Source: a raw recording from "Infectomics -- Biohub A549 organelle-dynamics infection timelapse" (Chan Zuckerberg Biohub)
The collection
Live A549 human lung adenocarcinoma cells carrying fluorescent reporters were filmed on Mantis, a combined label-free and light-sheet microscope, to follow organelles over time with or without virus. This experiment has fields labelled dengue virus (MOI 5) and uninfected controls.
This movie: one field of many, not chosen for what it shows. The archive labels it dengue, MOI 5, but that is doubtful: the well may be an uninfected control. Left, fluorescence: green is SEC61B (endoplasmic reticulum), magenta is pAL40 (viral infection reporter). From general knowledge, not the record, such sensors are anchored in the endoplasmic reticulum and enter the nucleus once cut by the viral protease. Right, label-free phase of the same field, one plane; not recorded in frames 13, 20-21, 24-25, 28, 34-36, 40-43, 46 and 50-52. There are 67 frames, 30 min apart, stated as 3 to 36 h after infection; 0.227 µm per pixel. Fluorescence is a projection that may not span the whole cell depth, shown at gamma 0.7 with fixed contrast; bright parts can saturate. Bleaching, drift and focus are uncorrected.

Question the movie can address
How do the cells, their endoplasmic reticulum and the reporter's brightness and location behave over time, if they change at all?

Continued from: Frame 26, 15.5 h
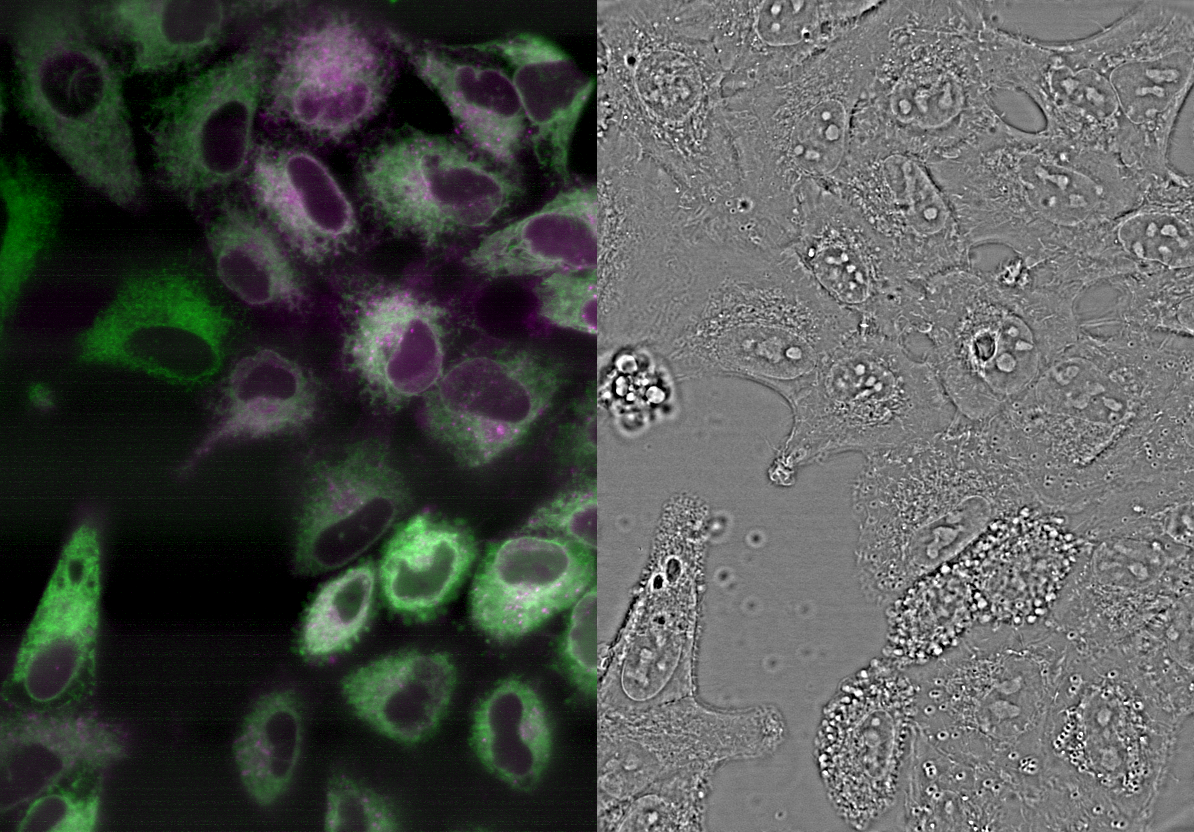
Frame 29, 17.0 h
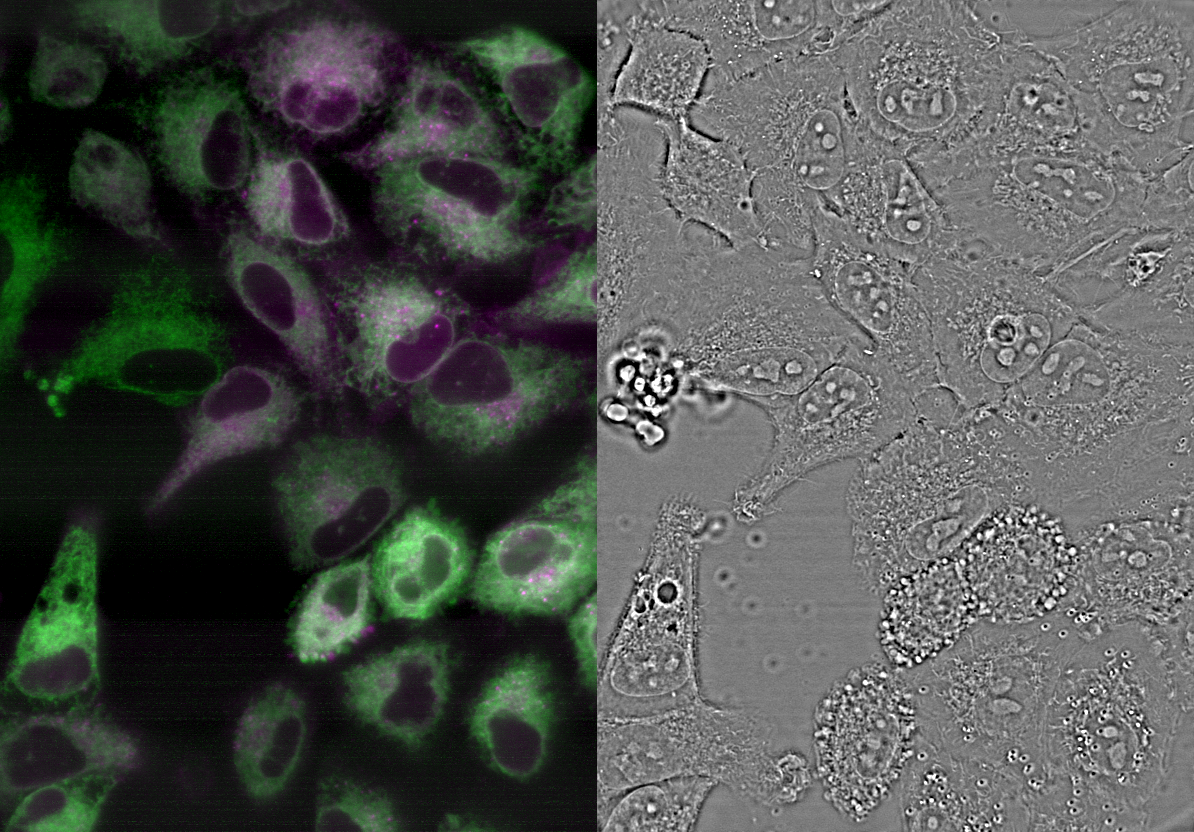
Another A549 cell divides, confirming my guess that the upper-left cell's nuclear folds preceded mitosis. The folds persist at 16.0 h; by 16.5 h the cell has contracted and its ER surrounds a dark bar, probably aligned chromosomes, and at 17.0 h two daughters lie well apart. The folded stage lasted at least half an hour, whereas division followed within about an hour.

Elsewhere the sheet keeps closing: cells at the upper right spread into the small gap between them, and the polarised lower sister lengthens its tail toward free space while its nucleus becomes smoother. In the central cell, SEC61B follows a notch where the refractile inclusion meets the nucleus, so the inclusion probably indents the envelope. The dead cell body at the left loosens at 17.0 h into a loose cluster of refractile pieces, some still SEC61B-positive, without clearly dispersing.

A pAL40 spot persists in the central nucleus from 16.0 h, but no nucleus shows a clear diffuse rise, and infection remains unsupported.

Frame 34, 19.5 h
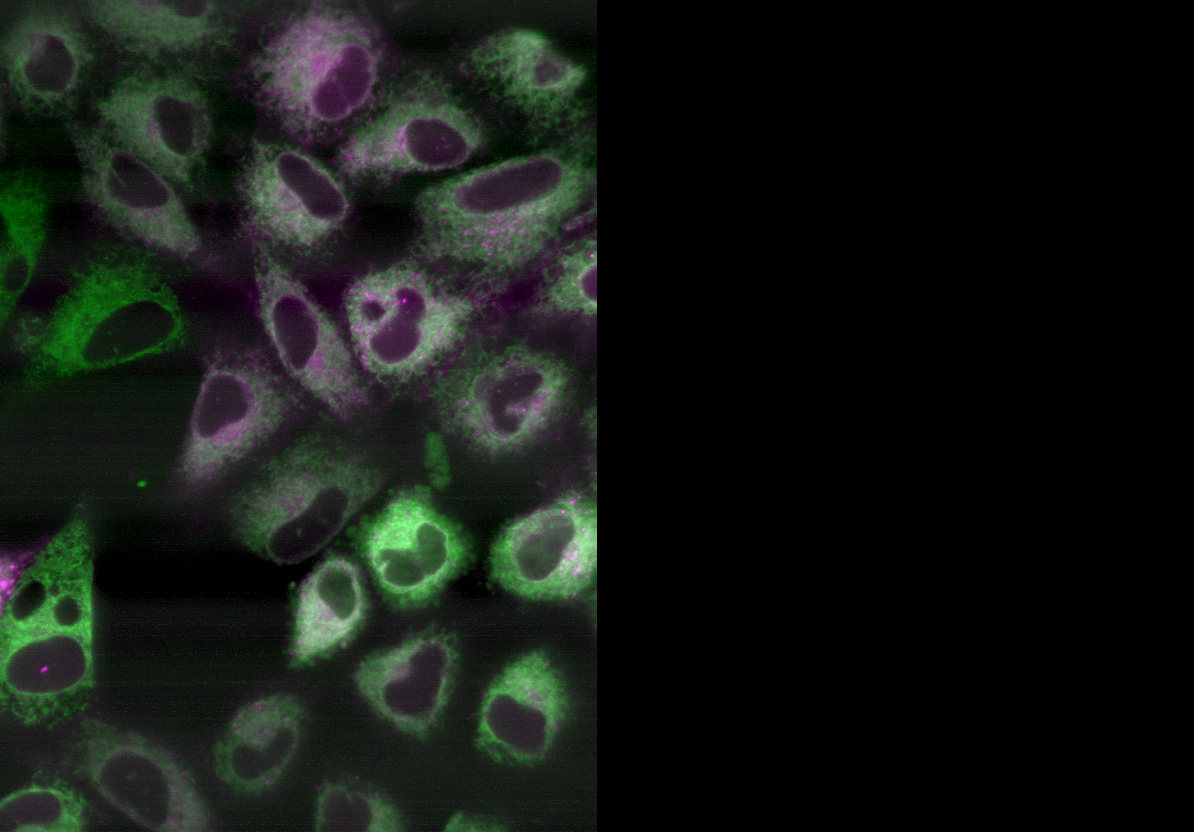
No A549 cell clearly divides in this interval; the cells mostly respread, migrate and remodel their interiors. The upper-left daughters rebuild SEC61B-rimmed nuclei with nucleoli by 18 h and flatten; one keeps a nuclear fold, so folds alone do not predict mitosis. The polarised sister pulls in its long tail between 18 and 19 h, fast compared with its earlier extension, probably as its rear adhesion lets go. A cell with unusually strong pAL40 in its puncta and margin crawls into view at the left edge from 17.5–18 h; its nucleus is not yet seen, so its brightness says nothing about cleavage.

In the lower-left SEC61B-rich cell, ER-free holes matching refractile bodies enlarge, which suggests growing or fusing vacuoles. The central cell's nucleus curves around its own inclusion, supporting indentation. One studded lower cell smooths and spreads by 18.5 h with its nucleus intact, so its surface projections were reversible rather than a sign of death.

A compact pAL40 spot appears in the lower-left cell's nucleus by 18.5–19 h and persists, but the surrounding nucleoplasm stays dim. That could be an aggregate or envelope fold; without a diffuse nuclear rise, infection remains unsupported.

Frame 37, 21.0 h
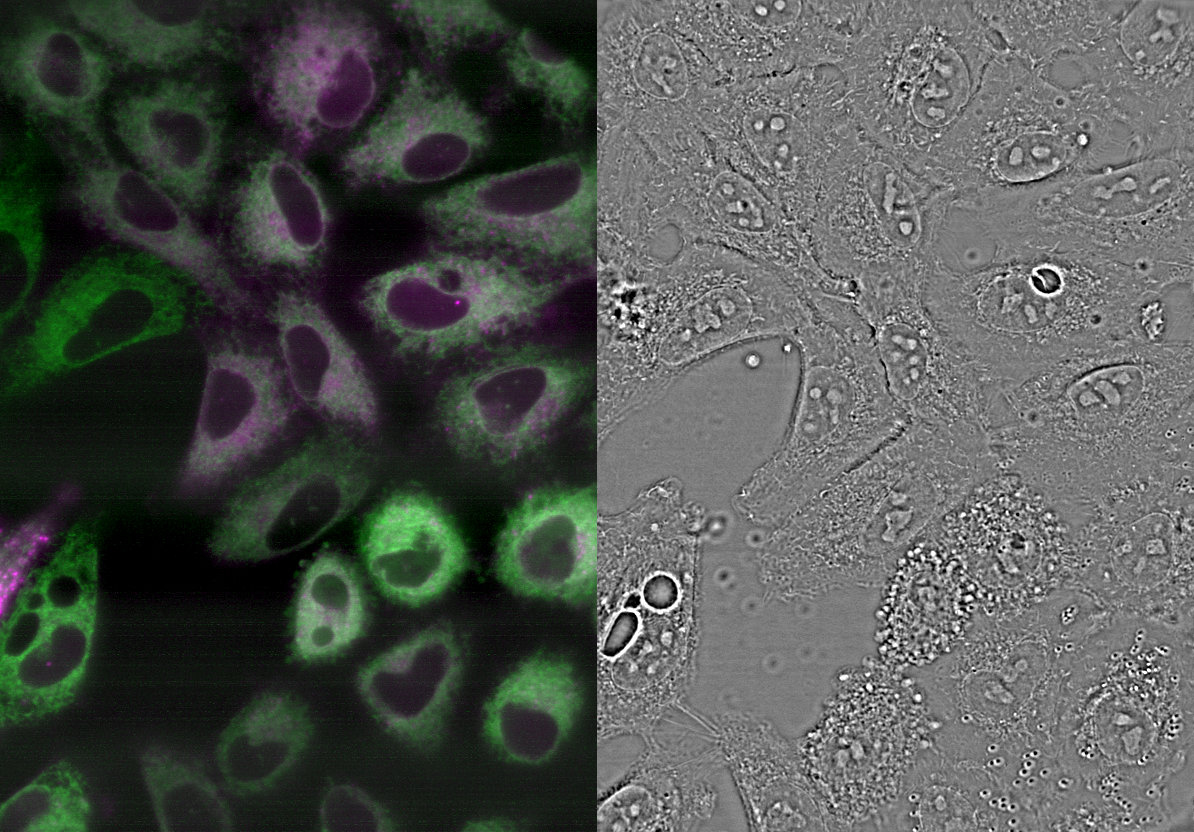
No A549 cell visibly divides between 19.5 and 21 h; the main activity is nuclear reshaping during migration. In the cell below the central one, a deep SEC61B-lined cleft makes the nucleus look double at 20.5 h, then it opens into one smooth outline by 21 h. The pAL40-rich top cell also loses its nuclear folds without dividing, so folding often reflects a pliable envelope rather than prophase.

The central cell stretches toward its right-hand neighbours, and its nucleus becomes bean-shaped around the inclusion, a refractile sphere in phase. In the lower-left cell, enlarged vacuoles press on a nucleus that dents by 20.5 h. The small studded cell again shows a second ER-free compartment from 20 h. Its nucleus was deeply lobed after its birth at 9 h, and the compartment has the same faint signal, so it is probably a lobe joined outside the imaged depth; the cell's surface is densely blebbed, but its nucleus persists.

The central nuclear pAL40 spot persists while the lower-left one fades, and neither nucleoplasm brightens. A comparable sensor reached half its final nuclear signal about 14 h after infection (PMC9640912), and in two other wells of this row labelled dengue most reporter-bearing nuclei already outshine their cytoplasm by 17.5 h. The absence of any such gain here argues against productive infection in the reporter-positive cells.

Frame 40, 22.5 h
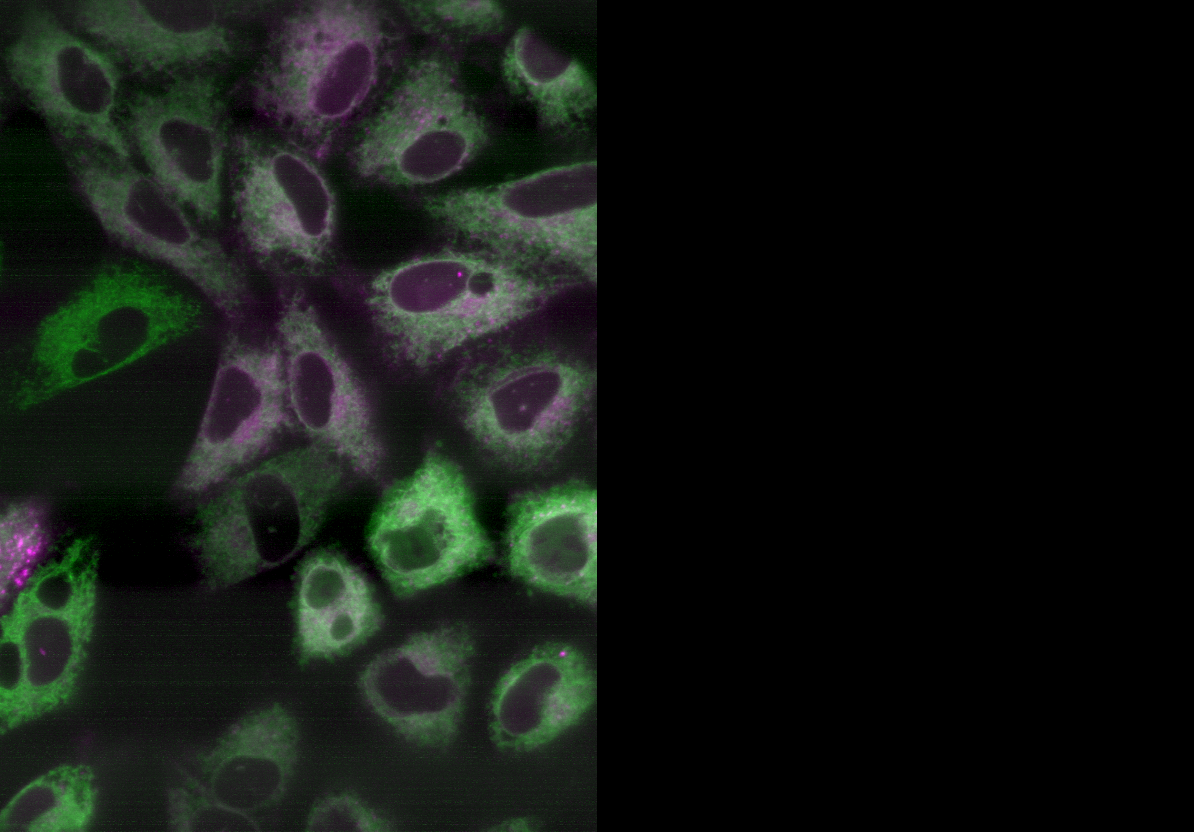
The A549 cells change shape without dividing, and the lower blebbed cells start to respread. The roundest SEC61B-rich one sheds its dense surface studding between 21 and 21.5 h, becomes angular, and by 22.5 h extends a broad point toward its neighbours. Its nucleus persists throughout, again arguing that the blebs are reversible, perhaps through stronger attachment of the cortex to the membrane. Its smaller neighbour is still studded at 22 h but has broadened by 22.5 h, keeping its ER-free holes.

In the central cell the inclusion slides from the nuclear hollow to the nuclear tip by 22 h, and the bean-shaped nucleus recovers a smooth oval. That reversal supports mechanical indentation of an elastic nucleus. The nucleus in the pale cell below turns steadily upright as the cell reorients, probably through cytoskeletal forces.

The lower-left nuclear pAL40 spot is clear again, so my report that it faded probably reflected focus. No nucleoplasm shows a sustained rise, so infection remains unsupported.

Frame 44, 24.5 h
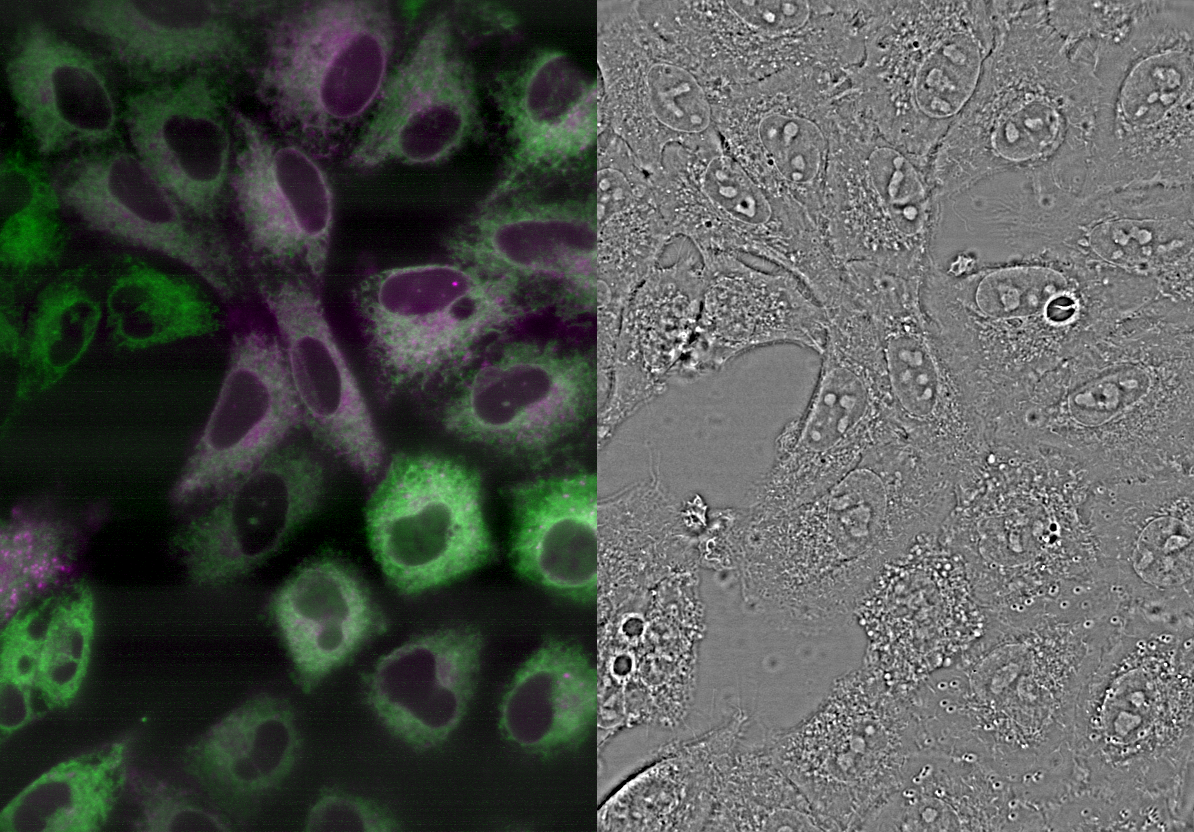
Cell division resumes in two SEC61B-rich A549 cells on the left, the first clear mitoses since 17 h. The vacuolated lower-left cell is round by 23.0 h with an ER-free notch, is two compact bodies at 23.5 h, and respreads by 24.0 h. Refractile bodies and ER-free holes remain in the daughters, so vacuole-like inclusions neither block mitosis nor disappear through it. Its nuclear pAL40 spot is no longer evident, perhaps dispersed when the envelope broke down.

The cell above it, which carries almost no pAL40, shows bright nuclear folds at 23.5 h, rounds around a dark central bar (probably aligned chromosomes) at 24.0 h, and is two spreading daughters with folded, SEC61B-rimmed nuclei by 24.5 h.

The small studded cell broadens, and its two ER-free areas now join. Their similar faint signal and the lack of a matching refractile body support one lobed nucleus rather than a vacuole.

Nuclear pAL40 does not clearly rise, and continued division shows these cells remain viable, though division alone cannot exclude infection and cells without the reporter could not show it.

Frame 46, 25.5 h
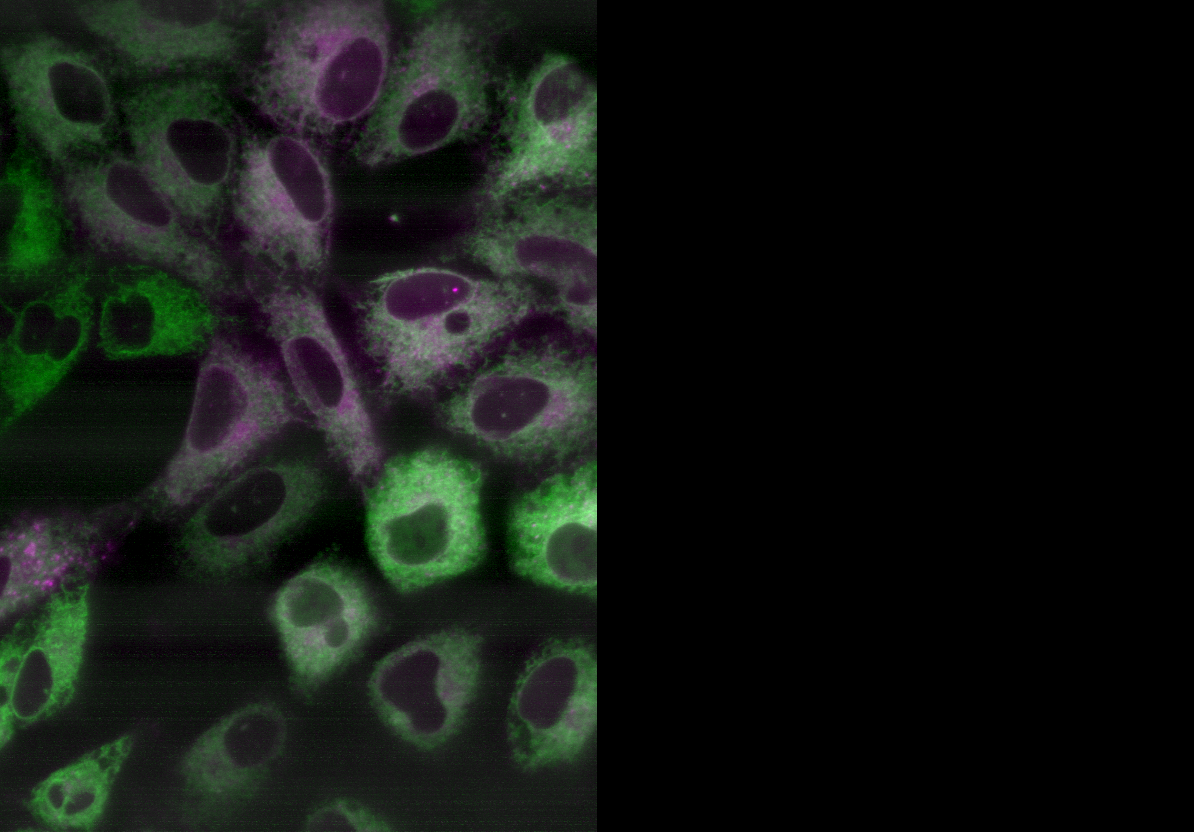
Another A549 cell probably divides while the sheet closes a gap on the left. The SEC61B-rich cell at the lower-left edge is spread at 24.5 h and rounded with a bright phase rim at 25.0 h. By 25.5 h a much smaller cell is in its place, with two small ER-bounded compartments that are probably lobes of a re-forming nucleus. No sister is visible and may lie outside the field, so this division is inferred.

The daughters born by 24.5 h expand their crumpled nuclei into larger outlines with SEC61B-lined clefts, consistent with envelope growth before full smoothing. The pAL40-speckled left cell and the triangular cell extend toward each other, and their thin processes appear to meet by 25.5 h. The pale cell's nucleus, upright at 24.5 h, turns oblique mainly after 25.0 h, so nuclear orientation remains mobile.

The central cell's pAL40 spot persists, but no nucleoplasm clearly brightens, leaving infection unsupported.

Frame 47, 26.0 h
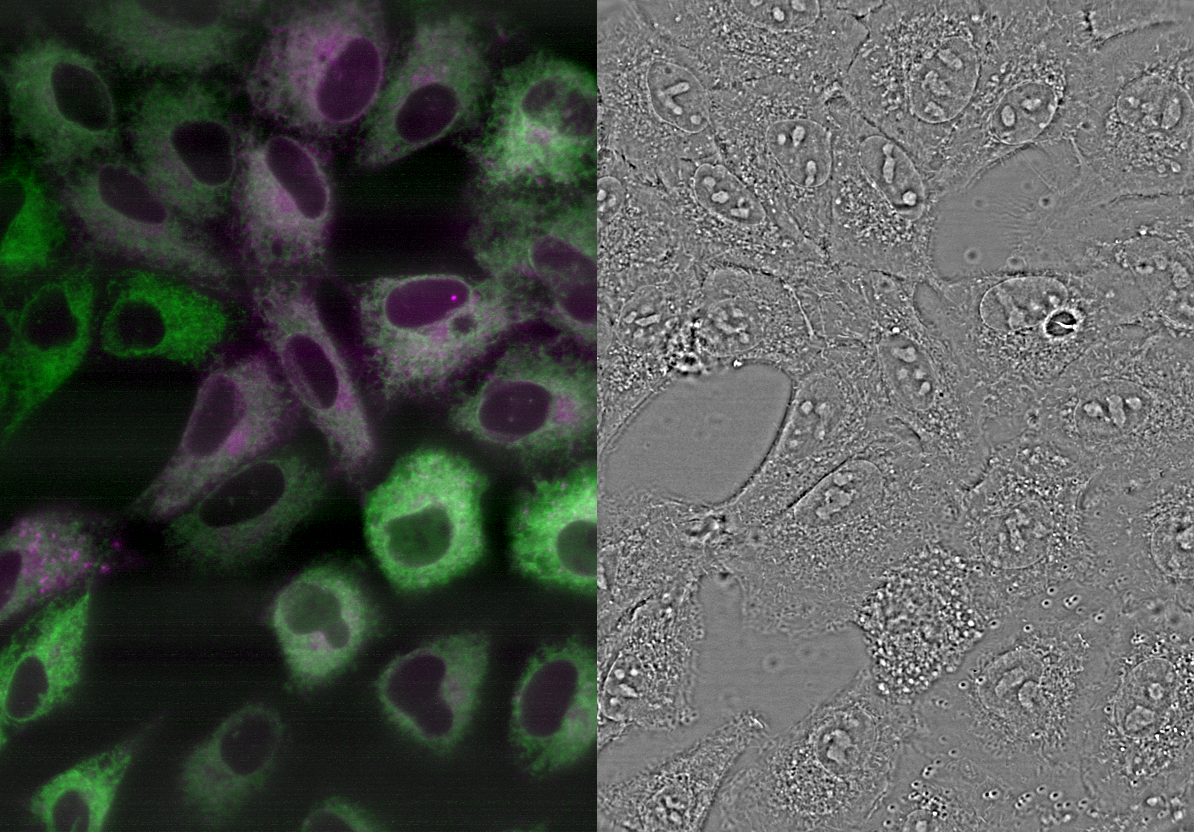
The youngest A549 daughters are finishing nuclear rebuilding, and no cell visibly divides. In the left-hand pair born by 24.5 h, the SEC61B-lined clefts are gone: the nucleus that looked double is now one outline and its sister's notch has rounded out, probably as the growing envelope fills and flattens. The small lower-left edge cell has broadened, and its separate compartments have become one nucleus with nucleoli in phase. That fits recent mitosis, although its sister remains unseen.

The small, still-studded cell's two ER-free areas now form one continuous lobed outline, strengthening the nuclear-lobe reading. Its larger SEC61B-rich neighbour remains spread without dense blebs.

Phase supports contact between the triangular and pAL40-speckled cells, whose margins form a bridge below a smooth-edged gap; the curved edges probably reflect tension along the cell borders. The central inclusion and nuclear pAL40 spot persist, but no nucleoplasm clearly brightens, so infection is still unsupported.

